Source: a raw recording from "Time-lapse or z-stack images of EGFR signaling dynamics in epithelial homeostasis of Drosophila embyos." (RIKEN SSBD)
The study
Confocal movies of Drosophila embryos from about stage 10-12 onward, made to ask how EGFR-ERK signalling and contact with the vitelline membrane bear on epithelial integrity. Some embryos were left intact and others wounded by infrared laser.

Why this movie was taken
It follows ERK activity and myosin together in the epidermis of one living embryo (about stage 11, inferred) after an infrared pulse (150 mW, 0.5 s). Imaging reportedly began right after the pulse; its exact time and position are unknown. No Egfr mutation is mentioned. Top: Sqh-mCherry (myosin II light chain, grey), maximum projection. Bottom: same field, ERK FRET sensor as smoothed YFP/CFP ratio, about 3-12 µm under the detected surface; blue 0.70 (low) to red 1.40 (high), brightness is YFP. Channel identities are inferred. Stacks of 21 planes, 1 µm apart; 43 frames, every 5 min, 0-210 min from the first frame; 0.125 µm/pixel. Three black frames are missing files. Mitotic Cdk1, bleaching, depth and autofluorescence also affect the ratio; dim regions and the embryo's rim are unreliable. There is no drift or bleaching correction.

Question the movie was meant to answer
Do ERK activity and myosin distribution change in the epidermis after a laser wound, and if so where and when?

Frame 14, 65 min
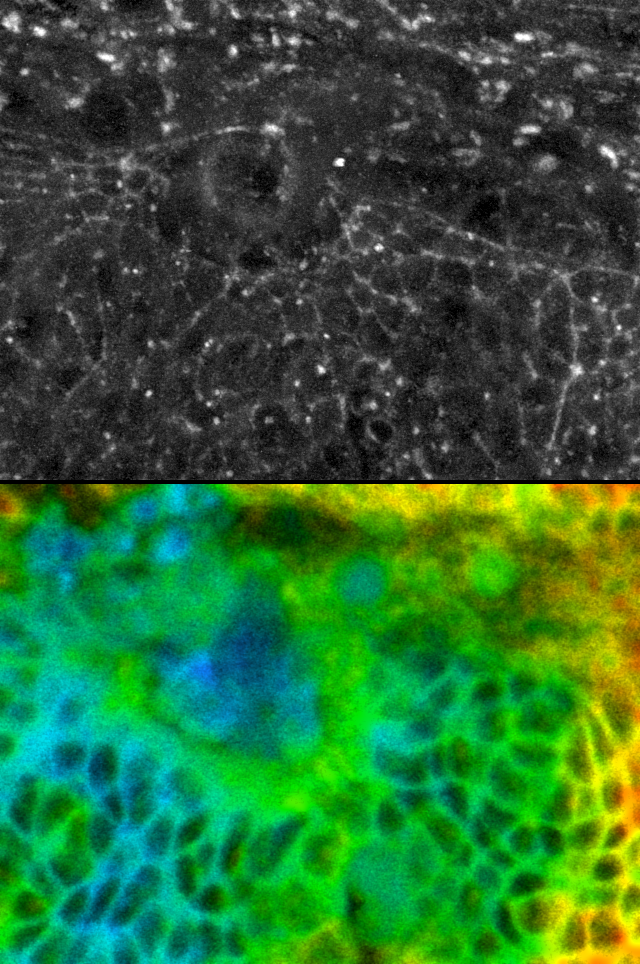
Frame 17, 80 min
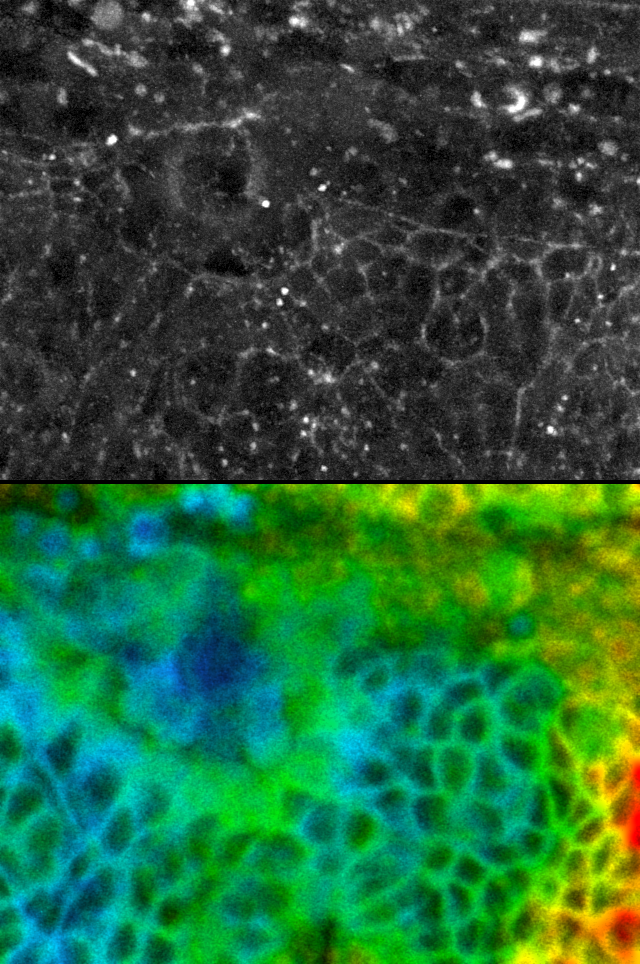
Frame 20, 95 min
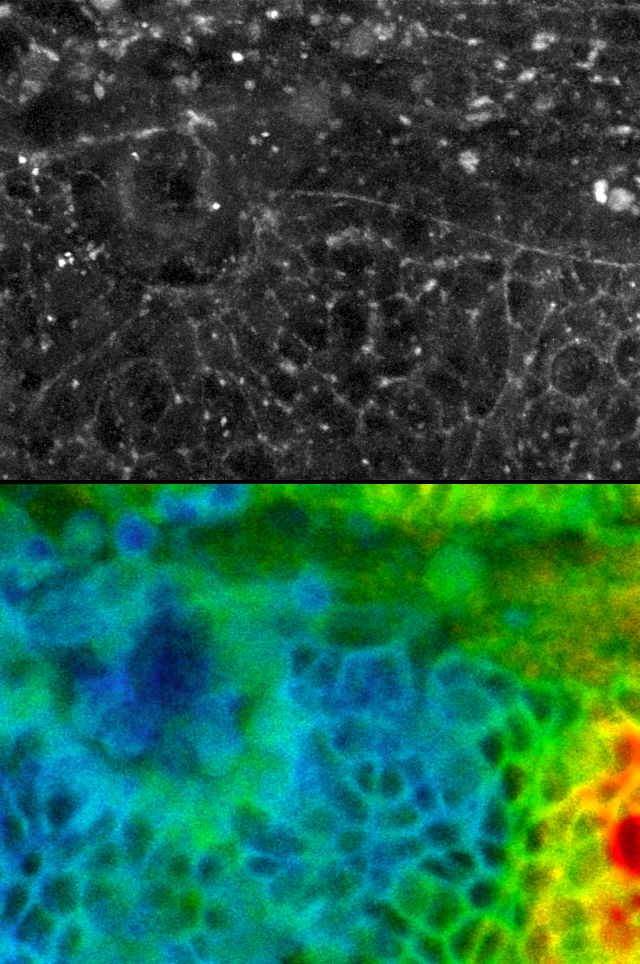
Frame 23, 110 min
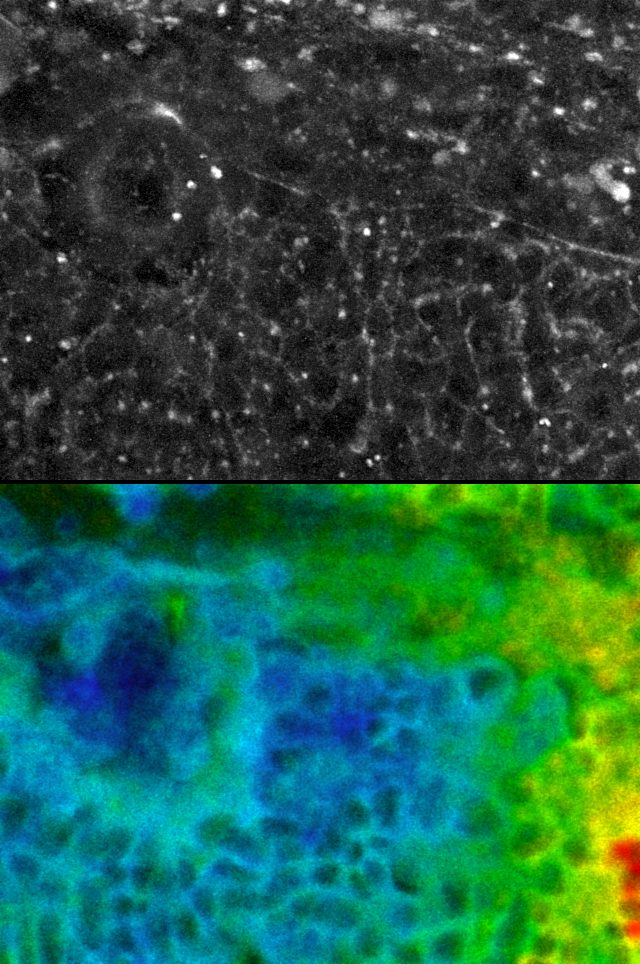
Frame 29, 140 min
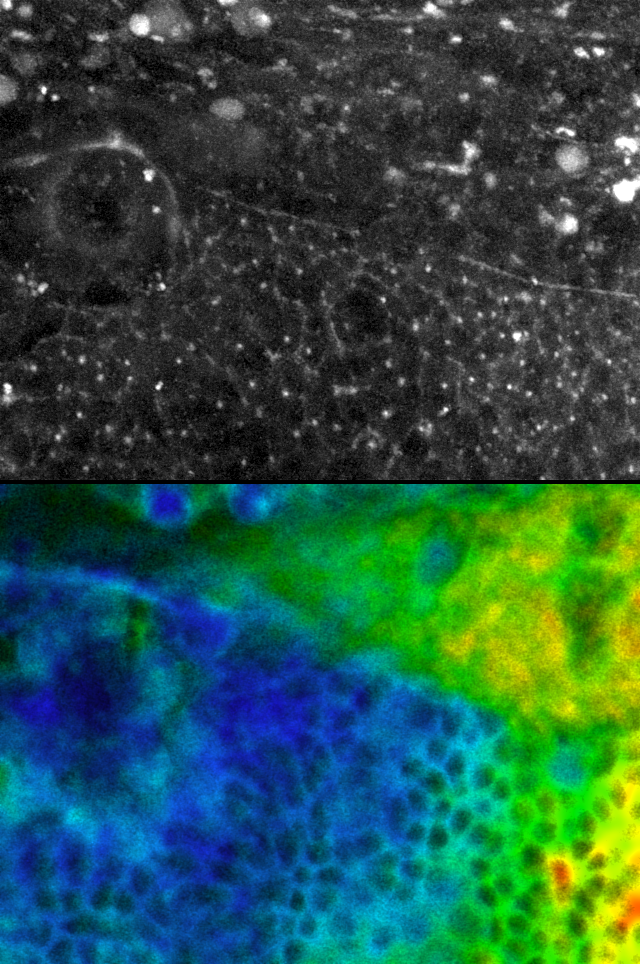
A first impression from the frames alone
The step between low- and high-ratio epidermis tracks the original edge of the imaged field, so exposure history may create much of the ERK gradient. Seen: from about 65 min a fairly sharp ratio step crosses the epidermis (clear at 95-120 min, then low/intermediate/high bands at 165-190 min) and drifts with the tissue, about 35-40 µm from the wound centre judged by eye. Using the wound's drift as a guide, the step lies close to where the field edge was at 0 min. Cells beyond it entered later and read high. The opposite epidermis, first seen at about 185-190 min, also reads well above the long-imaged epidermis. Inference: YFP bleaching faster than CFP would lower the ratio in long-imaged cells. This would weaken a wound-induced refractory zone and explain much of the field-wide fall, while sparing the early rim excess, since rim and neighbours shared the same exposure. Against a pure bleaching account, that flank already read high at 0 min, and the newly entered epidermis has its own gradient. A real segmental or compartment boundary moving with the tissue would look similar.

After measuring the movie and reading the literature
Low-ERK zone follows the first picture's edge
In one wounded fly embryo, the border between skin that appears low and high in ERK activity lies close to where the picture's edge was in the first frame, and all 12 groups of skin cells that entered later also lost signal after entering view, so time under the microscope probably makes much of the pattern, although the cause was not tested.

After an infrared wound, the epidermis of this one embryo seems to split, from about 65 min, into low-ERK tissue near the wound and high-ERK tissue beyond. Is that border biology, or a record of where the microscope had been looking?

First, what could not be settled. There is no second embryo, no phospho-dead sensor and no unexposed control. The best internal control came out against simple bleaching: over 30 min all 168 epidermal patches lost ratio, but only 72 of 168 amnioserosa patches did (patches overlap). Tissue under the same light therefore behaves differently, perhaps through real ERK activity, probe supply or depth.

What is seen: tissue drifts left, probably with germ-band retraction (inferred), and new epidermis enters from the right. I carried the right edge of the first image forward by tracking; a tracheal-pit landmark agreed to about 20 px up to 65 min. In all 11 frames tested the ratio bends within 60 px (7.5 µm) of that line, but in 5 of 11 it is more than 30 px away, and it drifts from one side to the other. Trackers based on one channel differ by up to 40 px, so the match is close but not exact.

All 12 groups of cells entering between 25 and 155 min start at 1.21-1.33 and then fall, at rates differing 2.7-fold. Time in the field alone explains 87% of the variance and absolute time 16%. YFP rises more than CFP across the line in 11 of 11 frames, though CFP and mCherry are often brighter there too. The newly seen opposite flank reads higher than the old flank at 4 of 4 positions, but has its own gradient. A fixed pattern plus a decline fits slightly better than age plus time, but it must begin near the field edge and cancel the decline by chance.

I therefore put exposure history as the main source of the late border at about 80%. Unequal bleaching is the likely cause but untested; light-induced ERK loss would look the same. The layer averaging could add a gradient, but not a border that moves with tissue.

For the biology, this movie alone cannot show a late wound-induced refractory zone or a slow ERK decline. The early response differs: 4 of 4 patches fell 0.13-0.19 between 10 and 30 min, faster than any late cohort, and the published claim concerns that phase. The passages read do not mention the late border. That unequal bleaching mimics FRET change is in print (PMC5607329); only this instance is new.

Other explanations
1. A real segmental or anteroposterior ERK boundary moving with the tissue, plus a general decline. For: same-direction gradient in the fresh opposite flank; fit as good as exposure; stable amnioserosa; the pattern also shows in brightness. Against: it must start near the first field edge by chance, and its slope must cancel the decline so that fresh cells stay near 1.2-1.3. About 12% as the main cause; very likely a minor contributor.

2. Light-induced real ERK loss in epidermis. Same geometry, and could spare amnioserosa. Not excluded by any measurement here. About 12%; it is part of the 80% for exposure history.

3. A wound-induced low-ERK zone ending 35-40 µm away. For: the low region surrounds the wound. Against: the limit is nearly straight and not an arc, and tissue well outside it also falls once in view. About 4%.

4. Depth, curvature or rim optics, or the projection. The ratio is smoothed and averaged over about 3-12 µm under a detected surface, and Sqh is a maximum projection. A tilted or badly detected surface could add a left-right gradient, and CFP and mCherry rising together fits that. Against it as the main cause: the border moves with tissue by more than 200 px. About 4%.

5. Clipping at 0.70 or 1.40. The values at the bend are mid-range, so it does not make the bend; it does hide the lowest late values.

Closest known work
Nearest: PMC5607329 (opened). It states that unequal photobleaching of the two proteins of a FRET sensor gives false FRET changes in time-lapse imaging and is close to impossible to correct. Same: the mechanism proposed here. Differs: cell-culture tests of acceptors, no moving tissue, no field-edge imprint. What is left as new is only the instance: an apparent ERK border near the first field edge in this movie.

PMC10108703 (opened): source of the movie. Same embryo type, sensor and wound; describes only the early response.

PMC6387119 (text searched for bleaching and phototoxicity, no match): review of ERK FRET imaging.

PMC4337632 (abstract only): ERK waves in wounded mouse skin; no exposure boundary.

PMC3226689 (abstract only): EGFR/ERK in fly wound repair; bears on the early response only.

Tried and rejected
- mCherry as an independent bleaching marker: brighter beyond the edge in 11 of 11 frames, but its bend is at -110 px with low gain and late cohorts hardly fade. Not counted as support.
- Amnioserosa as an equal-exposure control: did not fade. Counts against uniform bleaching.
- Two-frame-step tracking: about 50 px off early, failed late.
- Sqh-only tracking: edge 30-40 px left of the main track. Kept as part of the error.
- Absolute time alone: R² 0.16, rejected.
- Age curve transferred to farther tissue: error 0.11, better than absolute time (0.24), but bias +0.10.
- Slow bleaching as cause of the early fall: 4 of 4 tracked patches fell 0.13-0.19 between 10 and 30 min, faster than the steepest late cohort (0.0048/min, about 0.10 in 20 min).
- Automatic tracking after 180 min: correlation too low; opposite flank sampled by position only.

